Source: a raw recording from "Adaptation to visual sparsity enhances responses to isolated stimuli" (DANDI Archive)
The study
The authors image genetically targeted neurons of the motion-vision pathways in the optic lobe of living, head-fixed Drosophila viewing light and dark patterns. They ask how these neurons adapt to stimulus sparsity, that is, whether contrast changes are rare and isolated or dense.

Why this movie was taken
It is one of many recordings covering several cell types. Here L3 lamina neurons, postsynaptic to photoreceptors, express GCaMP6f (brighter = more calcium) in a female aged 2-7 days (listed genotype +;UASGC6f_+;0595_+). One optic lobe plane is shown for the first minute (0-59.69 s) of a 15 min recording; 195 frames, each averaging 4 raw frames, about 0.31 s apart at the stated 13 frames/s (the file also carries a conflicting rate of 3). Top: background-subtracted fluorescence. Bottom: difference from each pixel's median in the clip (grey none, white brighter, black dimmer). Both are smoothed, with fixed contrast. Stimulus identity and times are not recorded, scale is unknown, and orientation may be rotated or mirrored. Speckle is photon noise; paired black and white edges may be tissue motion; faint stripes are stray stimulus light. No further motion or bleaching correction was made.

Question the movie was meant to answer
Does L3 calcium change during visual stimulation, and if so when, where and in which direction?

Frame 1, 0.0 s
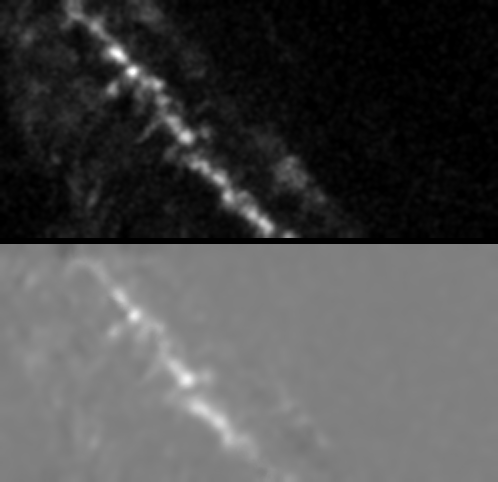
L3 neurons, one per column of the eye's map, carry photoreceptor signals from the lamina to the medulla. The beaded row is most likely their terminals, side by side in medulla layer M3. Because L3 axons end in M3 and normally do not arborize in the more distal layers (PMC5854465), the fainter patches running parallel are more likely L3 axons on their way in, or other labelled tissue, than a second set of L3 terminals.

From other work, photoreceptors release histamine in light, which opens chloride channels (Ort) on L3 and hyperpolarizes it. Dimming lifts this inhibition, L3 depolarizes, and voltage-gated channels admit calcium at its graded, non-spiking terminals. GCaMP6f should therefore brighten in the dark and dim in light. L3 also holds a sustained response that reports luminance to downstream pathways (PMC8967382), so the experiment can ask whether its responses to contrast change depend on how sparse those changes are.

At the start the terminals sit above their own clip median: much of the row is white in the difference panel, most strongly at a few swellings, while the surrounding tissue is near grey. The lack of matching dark edges along the row argues against simple tissue displacement. L3 is probably relatively depolarized, as in darkness or after dimming, but a transient at scan onset or early bleaching could also raise this first frame.

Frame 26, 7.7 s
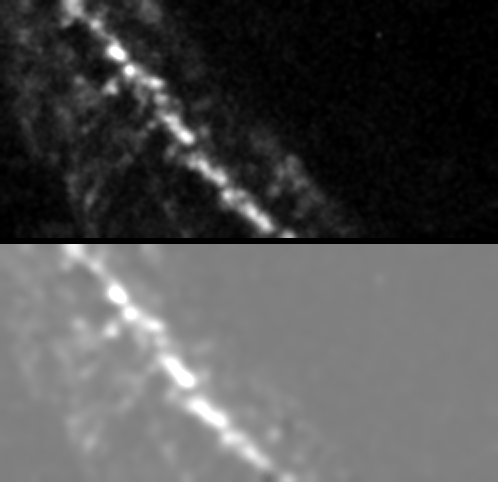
L3 terminals hold calcium high for about four seconds and then begin to cycle it. GCaMP6f climbs to about twice its clip median along the row by 0.9 s, relaxes slowly to about 70% above it by 4.0 s, collapses by 4.9 s, peaks again at 5.5 s, falls to a second low at 7.1 s and returns to a third peak at 7.7 s. The rise after the first frame makes early bleaching a poor explanation for the initial brightness.

Stray stimulus light in the unlabelled part of the field gives a rough record of the screen: it is mostly weak until 3.7 s, strong from about 4.0 to 4.9 s and again from 6.2 to 7.1 s, and weak while calcium is high. Calcium thus falls when light comes on and rises when it goes off, as expected if light-driven histamine release closes L3 down through Ort and dimming releases it. The slow decline during the first dark spell is then probably adaptation.

All columns change together, but not equally: at the lows the terminals beside the brighter parallel patch reach median while those at the far end stay well above it. The parallel patches follow only weakly, by some 20%, which argues against a global gain shift; part of that may be haze from the row.

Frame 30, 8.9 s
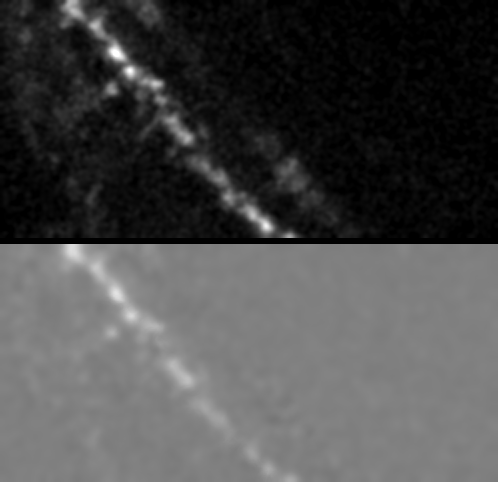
L3 terminals lose calcium again, in the third fall so far and at much the same pace as the two before it. GCaMP6f slips from its 7.7 s peak by about a quarter by 8.3 s, then drops faster to roughly a third of the peak by 8.9 s, still above the clip median. The slow part comes while stray stimulus light is still weak and may be adaptation in the dark; the fast part coincides with that light returning at about 8.6 s. Brighter input would restore histamine release and Ort inhibition, cutting calcium entry while pumps and buffers clear the ion, though GCaMP6f kinetics blur the timing.

The middle terminals and those beside the brighter parallel patch fall from saturated white to pale grey, whereas the terminals at the far end change much less. That resembles the unevenness of the earlier declines, so some columns may receive different input or hold a more sustained response.

The fine side processes and diffuse tissue beside the row dim too, as expected of neurites driven by the same input, and the parallel patches dim slightly. Tissue displacement in these frames is small and cannot account for the loss along the whole row.

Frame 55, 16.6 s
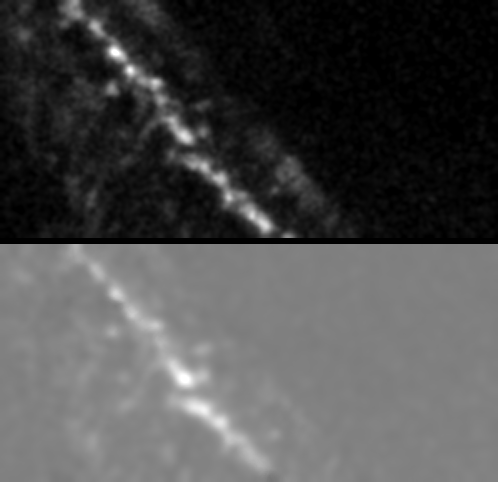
L3 terminals now cycle calcium with a regular beat of about 2.1 s. GCaMP6f reaches lows near 9.2, 11.4, 13.2 and 15.4 s and peaks near 9.8, 12.0, 14.2 and 16.0 s, and by 16.6 s it is already falling again. Stray stimulus light alternates with it, strong for about a second before and during each low and weak during each peak. L3 is therefore most likely following a flickering screen, with dimming cutting histamine release and brightening restoring it; this regularity and the match to the light make spontaneous fluctuation unlikely.

Each rise starts along the whole row at almost the same time, within about 0.1 s, as a change over the whole field would produce. The columns still differ in size of response, with the middle ones swinging most, and the terminals that earlier stayed bright at the far end also drop nearer median by 15.4 s. Both peaks and lows decline over this stretch, perhaps through adaptation or bleaching.

Fine side processes brighten with each peak. The diffuse tissue beside the row also follows and is usually already at or near its maximum when the terminals are still rising. The parallel patches follow weakly, by less than a fifth.

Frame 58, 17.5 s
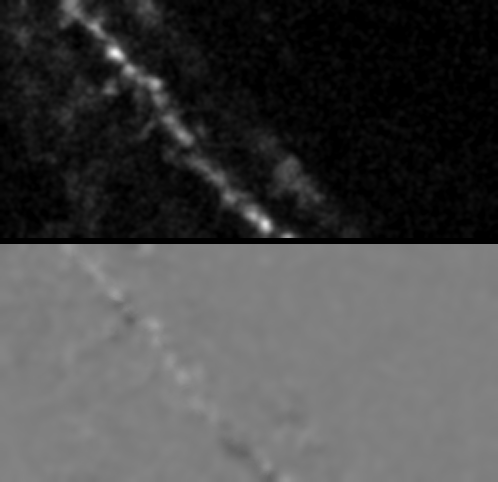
L3 terminals finish shedding the calcium of the latest peak. GCaMP6f had begun to slip by 16.3 s; it now falls fastest between 16.6 and 16.9 s, then more slowly until most of the row lies near its clip median at 17.5 s, about 1.5 s after the peak. Stray stimulus light is strong from 16.6 s, so the fall fits brighter input restoring histamine release and Ort inhibition. The decelerating end is what clearance by pumps and buffers would produce once calcium entry is cut. Indicator kinetics and frame averaging hide the true onset.

The middle terminals, which were brightest at 16.6 s, lose the most, and the fine side processes fade with them, so the larger signal there follows the light rather than persisting through it. The terminals remain visible at median, which marks their typical level in this clip and not an absence of calcium.

A few swellings, mainly beside the brighter parallel patch, dip slightly below median. Paired light and dark edges at 17.2 s, also on the parallel patches, point to tissue movement, so these small dips are not secure evidence of stronger inhibition.

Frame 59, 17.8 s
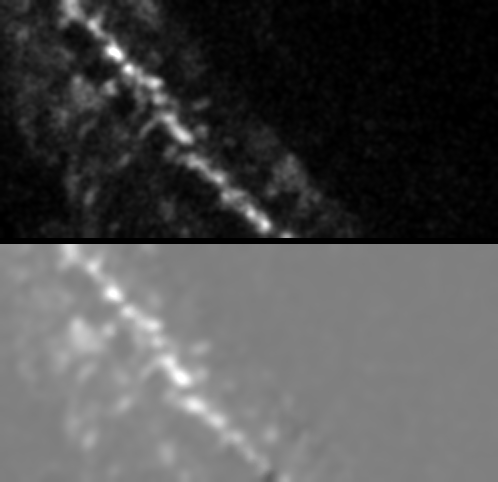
L3 terminals switch from calcium clearance to a steep calcium rise within one frame, about 0.3 s, whereas the preceding fall took more than a second. GCaMP6f jumps from about its clip median to some two-thirds above it along the row. Stray stimulus light has just weakened, as expected if dimming cut histamine release, relieved Ort inhibition and opened voltage-gated calcium channels. The rise comes on the same 2.1 s beat as those before it. The asymmetry fits fast entry against slower clearance, plus the indicator's own faster rise than decay.

The middle terminals gain most and those toward the far end also gain clearly, while the last ones beside the brighter parallel patch gain little, which may reflect uneven local contrast between columns.

Fine side processes, small spots flanking the row and a diffuse patch beside it brighten too; the diffuse patch more than doubles and is already at its maximum. These could be L3 branches or other labelled neurites responding to the same dimming. The parallel patches rise weakly. Sharper detail and small dark edges near the row's end suggest a slight tissue or focus shift that may exaggerate the jump.

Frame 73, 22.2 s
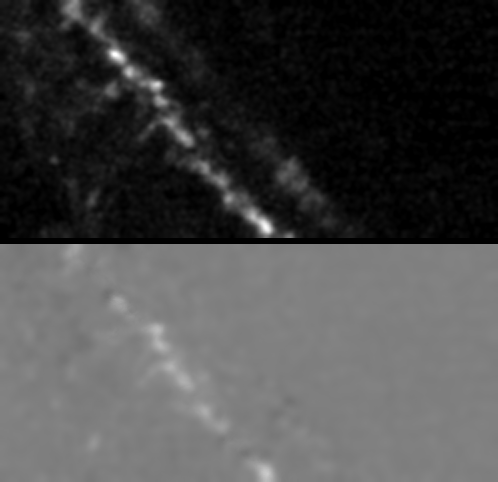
L3 terminals hold calcium high for about 3.5 s after the steep rise, much longer than the rhythmic swings before it and comparable to the opening plateau, then lose about half of it by 22.2 s. GCaMP6f stays near its peak at 18.5 s, declines by 20.0 s to an intermediate level, and changes little until 21.8 s. Stray stimulus light stays weak from 17.8 to 21.5 s and returns at about 21.8 s. A peak relaxing to a plateau in prolonged dimming fits L3's known sustained response to darkness (PMC8967382), and the final drop fits returning light restoring Ort inhibition, although a tissue shift at 22.2 s distorts it locally and probably explains the bright terminal at one end.

Terminals toward the far end relax almost to median by 20.0 s, while the middle ones and their fine side process stay elevated. In the opening dark spell the far end also lost a larger share of its signal. Columns thus seem to differ consistently in persistence, through what they view or through adaptation. The diffuse patch fades by 19.4 s, before the row, so it may belong to other neurites with a more transient response.

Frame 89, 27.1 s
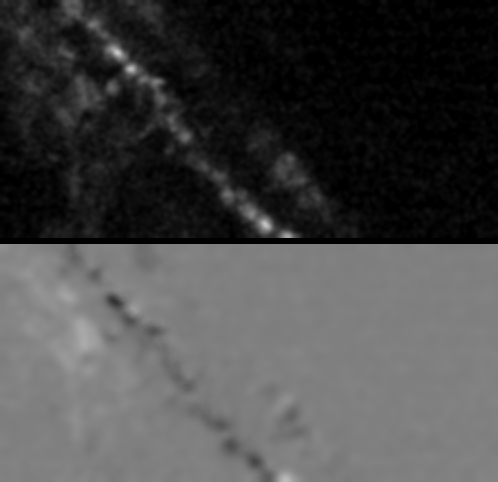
L3 terminals lose calcium in steps and settle below their clip median, the first clear row-wide and lasting dip so far. GCaMP6f drops quickly between 22.2 and 22.8 s, stays just below median until about 25 s, then sinks further to roughly a quarter below it near 26.5 s and is still low at 27.1 s. Stray stimulus light is strong throughout, and from 22 s it forms steady fine stripes across the unlabelled field, so the screen has probably gone from dark to a sustained brighter state. Histamine release would then keep Ort channels open, calcium entry fall, and pumps draw the terminals toward a lower level. L3's known luminance-holding response could produce such a maintained low state, though slow loss of dark adaptation could contribute to the later sinking.

Terminals toward the far end fall below median first, while the middle ones remain slightly above it until about 23.7 s, again suggesting unequal input or persistence between columns.

The diffuse patch beside the row brightens about twofold at 27.1 s while the terminals stay dim. It therefore need not follow L3 terminal calcium, which weakens the suggestion that it is L3 branches. Paired edges on the parallel patches show a small tissue shift in this frame, which may exaggerate some terminal dimming.

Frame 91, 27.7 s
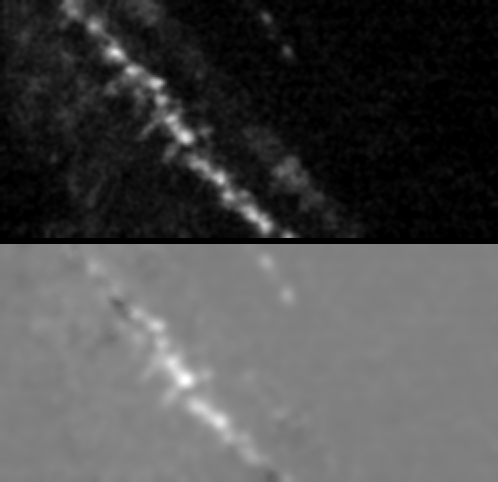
L3 terminals leave their low state and take up calcium again, but this time the rise travels along the row instead of starting everywhere at once. By 27.4 s GCaMP6f is above its clip median at the end farthest from the brighter parallel patch and through the middle of the row, while terminals beside the patch remain below it. By 27.7 s the middle has risen further and most of that lagging stretch has joined, whereas the far end has already slipped back toward median. Most of the row is crossed in about 0.4 s, against 0.1 s or less in the earlier rhythmic rises. Stray stimulus light stays on, so the field as a whole has not gone dark; a dark edge or bar moving across the eye's map, relieving Ort inhibition column by column, could produce this order. Uneven local contrast could too.

The fine side processes brighten with the middle terminals. The diffuse patch led the row and fades as the row peaks. Two isolated spots appear beyond the parallel patches, where no tissue was visible; they could be labelled axons cut across that carry calcium at this moment, or structures moved into the plane, though the tissue shift here is small.

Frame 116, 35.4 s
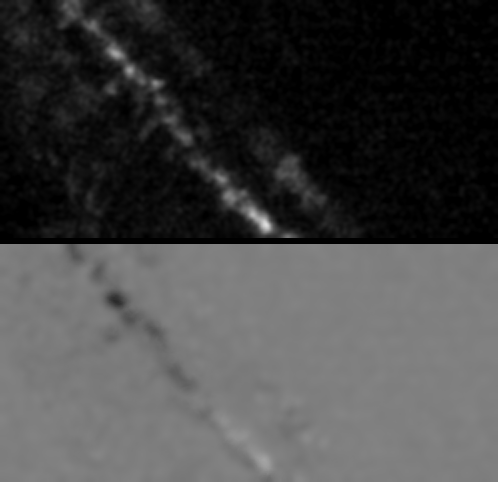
L3 terminals finish the wave in the order it began and then hold low calcium for several seconds. At 28.0 s GCaMP6f is highest beside the brighter parallel patch while the far end is already below its clip median; by 28.9 s most of the row is some 15% below it, and no row-wide peak appears through 35.4 s. Stray stimulus light stays on, so this fits sustained brighter input keeping Ort inhibition on, as after 22 s. From about 32 to 34 s the low state deepens slowly in the middle and toward the end farther from the patch. The largest drop is at a swelling with high baseline signal, so it need not mean stronger inhibition there.

By 35.4 s the row is split: terminals alongside and just beyond the brighter patch lie at or slightly above median while the others stay about 30% below. Different local light in those columns is a plausible cause, but the difference is small and a thin dark flank means tissue shift may contribute.

The fine side processes fade with the terminals. The isolated spots are still present at 28.0 s and gone by 28.9 s, so they lasted about as long as the wave.

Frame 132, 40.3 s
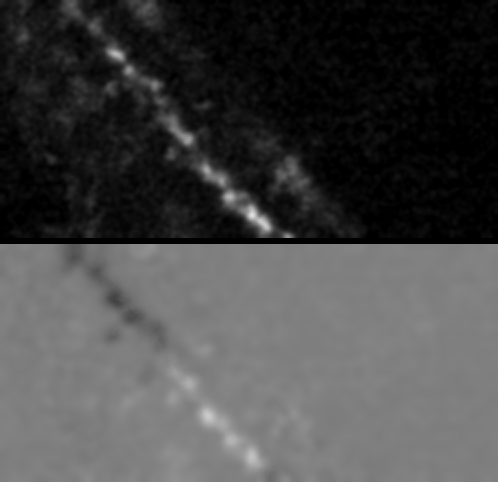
L3 terminals split into two groups of opposite sign, the clearest evidence so far that columns respond to separate local input. Until 40.0 s little changes: most of the row stays 15-30% below its clip median and the terminals beside the brighter parallel patch stay near it. Stray stimulus light remains on, so L3 is probably still held down by steady brighter input.

Between 40.0 and 40.3 s, GCaMP6f rises strongly from the middle of the row to the terminals alongside that patch, while the terminals at the opposite end fall from about 20% to more than 35% below median. A dark border entering the eye's map on the patch side could do this, relieving Ort inhibition in one set of columns. The simultaneous fall ahead of it might be lateral inhibition from the newly active columns, or a local brightening before the edge arrives.

Small processes flanking each half mostly change with it. The parallel patches brighten only weakly, so global gain is unlikely, and the tissue is nearly still in these frames, so tilting through the focal plane is a poor explanation for opposite changes of this size.

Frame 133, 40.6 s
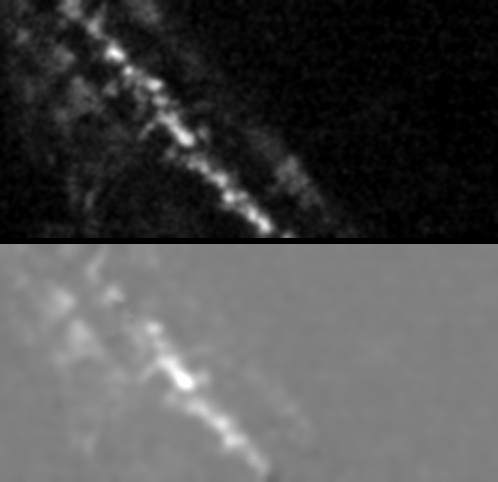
L3 terminals in the previously dim half regain calcium within about 0.3 s, so the opposite-sign split is short-lived. GCaMP6f rises most in the middle of the row, where the strongest signal now sits at more than twice its clip median. Beyond it, the formerly low terminals climb to between 10 and 30% above median. The terminals beside the brighter parallel patch stay high, and the last ones near that end hardly change. A dark edge crossing the eye's map could shift the peak this way, relieving Ort inhibition column by column. Stray stimulus light stays on, so the whole field has not dimmed; simultaneous dimming of unequally adapted columns would also not explain why the far end dipped just before it rose.

A fine side process at the middle terminals brightens with them. Diffuse patches beside the row double in the same frame and are already at their maximum, while the terminals nearest them are still rising. The tissue hardly moves between these frames, so the diffuse signal is probably calcium in labelled neurites and not a focus shift.

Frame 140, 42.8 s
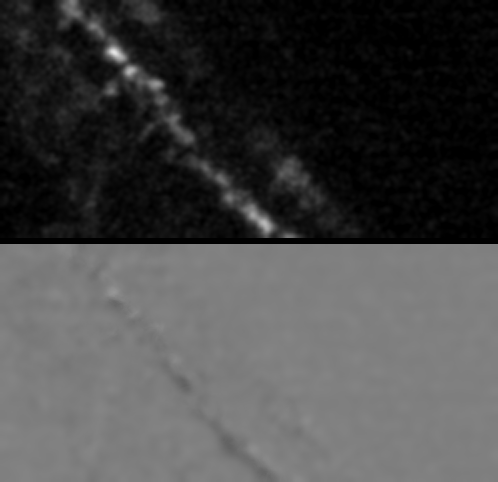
L3 terminals complete the calcium wave in sequence along the row and then return to a low state. At 40.9 s the last columns join: GCaMP6f rises strongly at the end farthest from the brighter parallel patch, while the middle terminals are already past their peak. By 41.2 s terminals beside the patch have faded most and the far end and middle stay highest. Rise and decline thus follow the same order across columns, opposite to the order near 27.4 s, strengthening the idea of a dark edge or bar crossing the eye's map and relieving Ort inhibition column by column. The front needs only about 0.4 s to cross, although differing adaptation may shape the decline.

Between 41.2 and 41.8 s most terminals drop near median, and the row then sits at or slightly below it, probably as histamine release restores inhibition. The shallow dips shift from the far end at 42.5 s to the middle and patch side at 42.8 s, and thin paired edges suggest tissue movement contributes.

The diffuse patches fade while the far terminals rise, so they need not belong to the same L3 cells. At 41.2 s isolated spots light up again beyond the parallel patches, in the same places as at 27.7 s; this recurrence suggests fixed labelled processes, perhaps axons, that become active with the wave.

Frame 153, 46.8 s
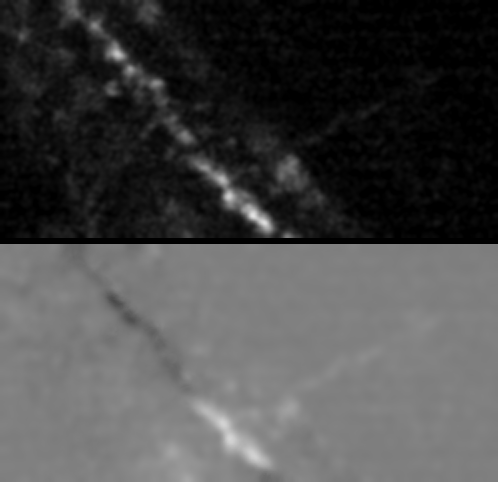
L3 terminals hold low calcium for about 3.5 s, then one group of columns abruptly takes calcium up. GCaMP6f stays below its clip median along most of the row through 46.2 s, probably because sustained brighter input keeps Ort inhibition on; stray stimulus light remains on throughout. The flicker of individual swellings is no larger than frame-to-frame variation.

By 46.8 s, terminals alongside the brighter parallel patch are strongly elevated, with a sharp boundary just past the middle of the row; those beyond it remain low. This repeats the 40.3 s split with the same side leading, supporting local dimming as a border enters that part of the eye's map. The terminal at the extreme end of the bright side is below median, perhaps already re-inhibited or displaced.

The patch, diffuse tissue beside the bright terminals and a thin neurite running outward from the patch brighten too. The neurite had brightened faintly at 40.3-40.6 s, also just as these columns became active, and the tissue barely moves here. It is therefore probably a labelled, responding process, perhaps an axon entering the medulla, although its identity is not shown.

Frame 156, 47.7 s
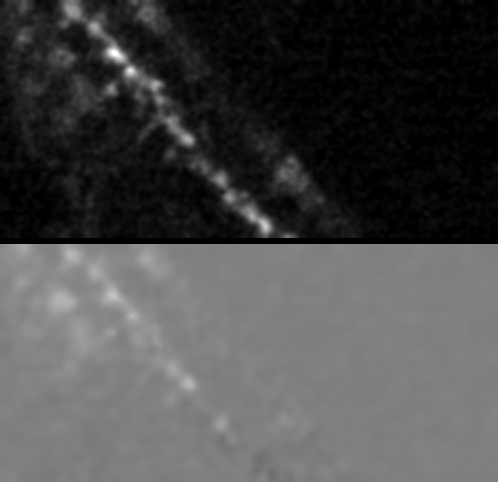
L3 terminals pass the calcium rise from column to column along the whole row in about 0.9 s. The GCaMP6f front leaves the columns beside the brighter parallel patch, takes in the middle terminals by 47.1 s while those beyond are still below their clip median, crosses most of that low stretch by 47.4 s and reaches the far end, weakly, at 47.7 s. Behind it, the first columns fall back to about median. The direction matches the 40.3-41.2 s wave, but the front moves at about half its speed, so the pace is not a fixed property of the row. A dark edge or bar crossing the eye's map, relieving Ort inhibition column by column, is now the best explanation; the decline behind it could be re-inhibition by light or adaptation.

Just before the front arrives, at 47.1 s, the far-end terminals dip from about 18% to 32% below median, as they did at 40.3 s. Such a dip ahead of the front could come from lateral inhibition by active neighbours, or from locally brighter input.

Diffuse patches beside the row brighten in roughly the same order, strongest at 47.4 s, and the parallel patch at the far end rises at 47.4-47.7 s. They may be retinotopic labelled neurites, though whether they belong to L3 remains unknown.

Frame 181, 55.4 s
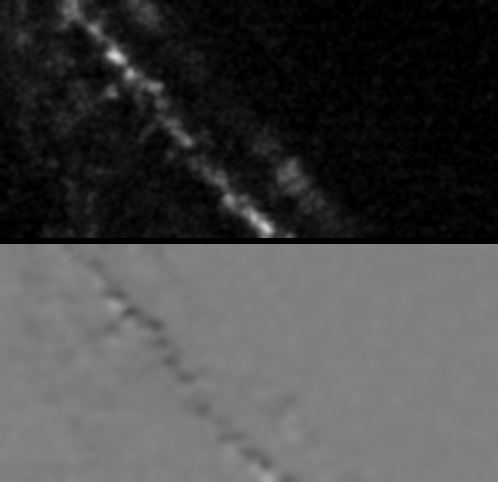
L3 terminals finish the travelling wave and hold low calcium for the rest of the interval. GCaMP6f falls from above its clip median at the far end and middle to at or below median along most of the row by 48.9 s, and the dip is nearly continuous along the row by 50.2 to 52.9 s. No new row-wide peak appears through 55.4 s. This third quiet period after a wave probably reflects sustained brighter input, with histamine keeping Ort open and calcium entry low; an absence of contrast changes or slow bleaching could add to it.

The dip is slightly shallower toward the far end by 54.2 s, hinting at adaptation, but paired light and dark edges at 48.9, 52.9 and 55.4 s show tissue shift. The bright swelling beside the row at 55.4 s is therefore not secure evidence of renewed calcium entry.

The diffuse patches lose their signal with the wave, supporting the idea that they are retinotopic labelled neurites. They settle near median without a clear dip, though their dim baseline would hide one.

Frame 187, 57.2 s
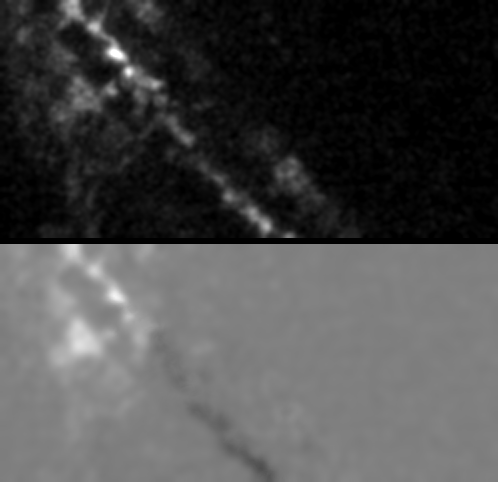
L3 terminals end the quiet period from the opposite side. By 57.2 s, GCaMP6f is well above its clip median at the end farthest from the brighter parallel patch, with the boundary near mid-row, while terminals alongside that patch remain below median. The previous two waves began beside the patch and only the 27.4 s one began here, so a fixed delay or adaptation gradient explains the order poorly. A dark edge entering the eye's map from the other side, relieving Ort inhibition there first, fits better, though the wave has yet to cross the row.

A dip runs ahead of the rise. The far terminals drop to about a third below median at 56.6 s; at 56.9 s the extreme far end is already rising while the columns next to it and in the middle are at their lowest; and at 57.2 s the patch-side end dips in turn. The far columns dipped in the same way just before the fronts at 40.3 and 47.1 s. Lateral inhibition from active neighbours or a bright flank ahead of the dark edge could cause it; slight tissue movement adds uncertainty.

The diffuse tissue beside the far terminals lights up at 56.9 s, just before them, and its peak shifts toward mid-row by 57.2 s. It was early in the waves coming from the other side too, so an offset receptive field alone does not explain the lead; a faster, more transient response in other labelled neurites is likelier.

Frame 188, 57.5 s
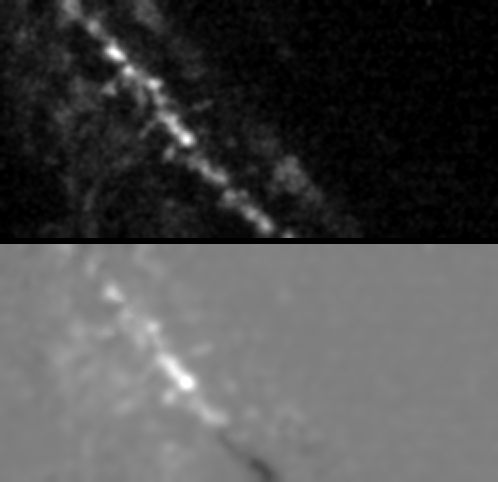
L3 terminals now carry the calcium rise across mid-row, opposite to the two previous waves. In about 0.3 s, the GCaMP6f front moves from the far half through the middle columns, which go from slightly below their clip median to the strongest signal in the row. Only the last terminals beside the brighter parallel patch remain low. This reversal supports a dark edge or bar crossing the eye's map the other way and relieving Ort inhibition column by column; a fixed delay between columns would not reverse.

Behind the front, the extreme far terminals drop almost to median within the same frame. Such a fast loss probably means calcium entry was cut by returning light, as behind a narrow dark bar, although rapid adaptation remains possible.

A fine side process and a small swelling beside the middle terminals brighten with them, as expected of L3 branches. The diffuse tissue loses most of its signal while the middle row peaks, so it again runs ahead of the terminals, supporting a separate neurite population.

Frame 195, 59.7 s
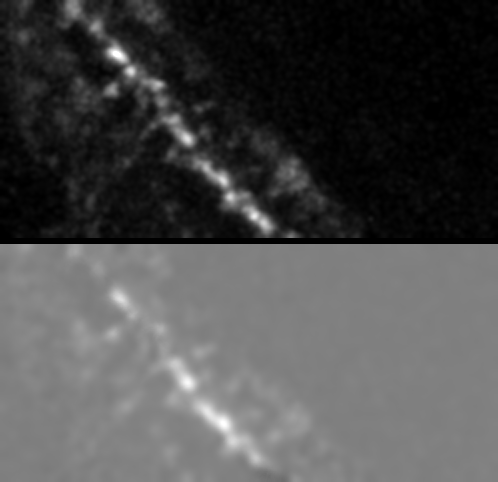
L3 terminals complete the reversed calcium wave, but this time most of the row does not return to a low state. By 57.8 s GCaMP6f is high in the columns beside the brighter parallel patch, the last to join, and by 58.2 s the middle has faded while the extreme far end dips slightly below its clip median. This order again fits a dark edge relieving Ort inhibition column by column.

At 58.5 s the middle terminals regain calcium while the terminals at the extreme patch-side end decline, and most of the row then fades only slowly, staying above median at 59.7 s. Stray stimulus light, steady since 22 s, weakens between 58.2 and 58.5 s, so the whole field has probably dimmed and L3 now gives its sustained luminance response. The level and the pattern across columns, strong in the middle and weak at the far end, resemble the plateau of 19-21.8 s. That return to the same level also makes bleaching a poor explanation for the low periods in between.

The diffuse tissue beside the far end brightens at 58.2 s, peaks at 58.5 s and fades while the terminals persist, further support for separate, more transient neurites. The parallel patch rises weakly and stays up, as it did during the earlier dark spells.

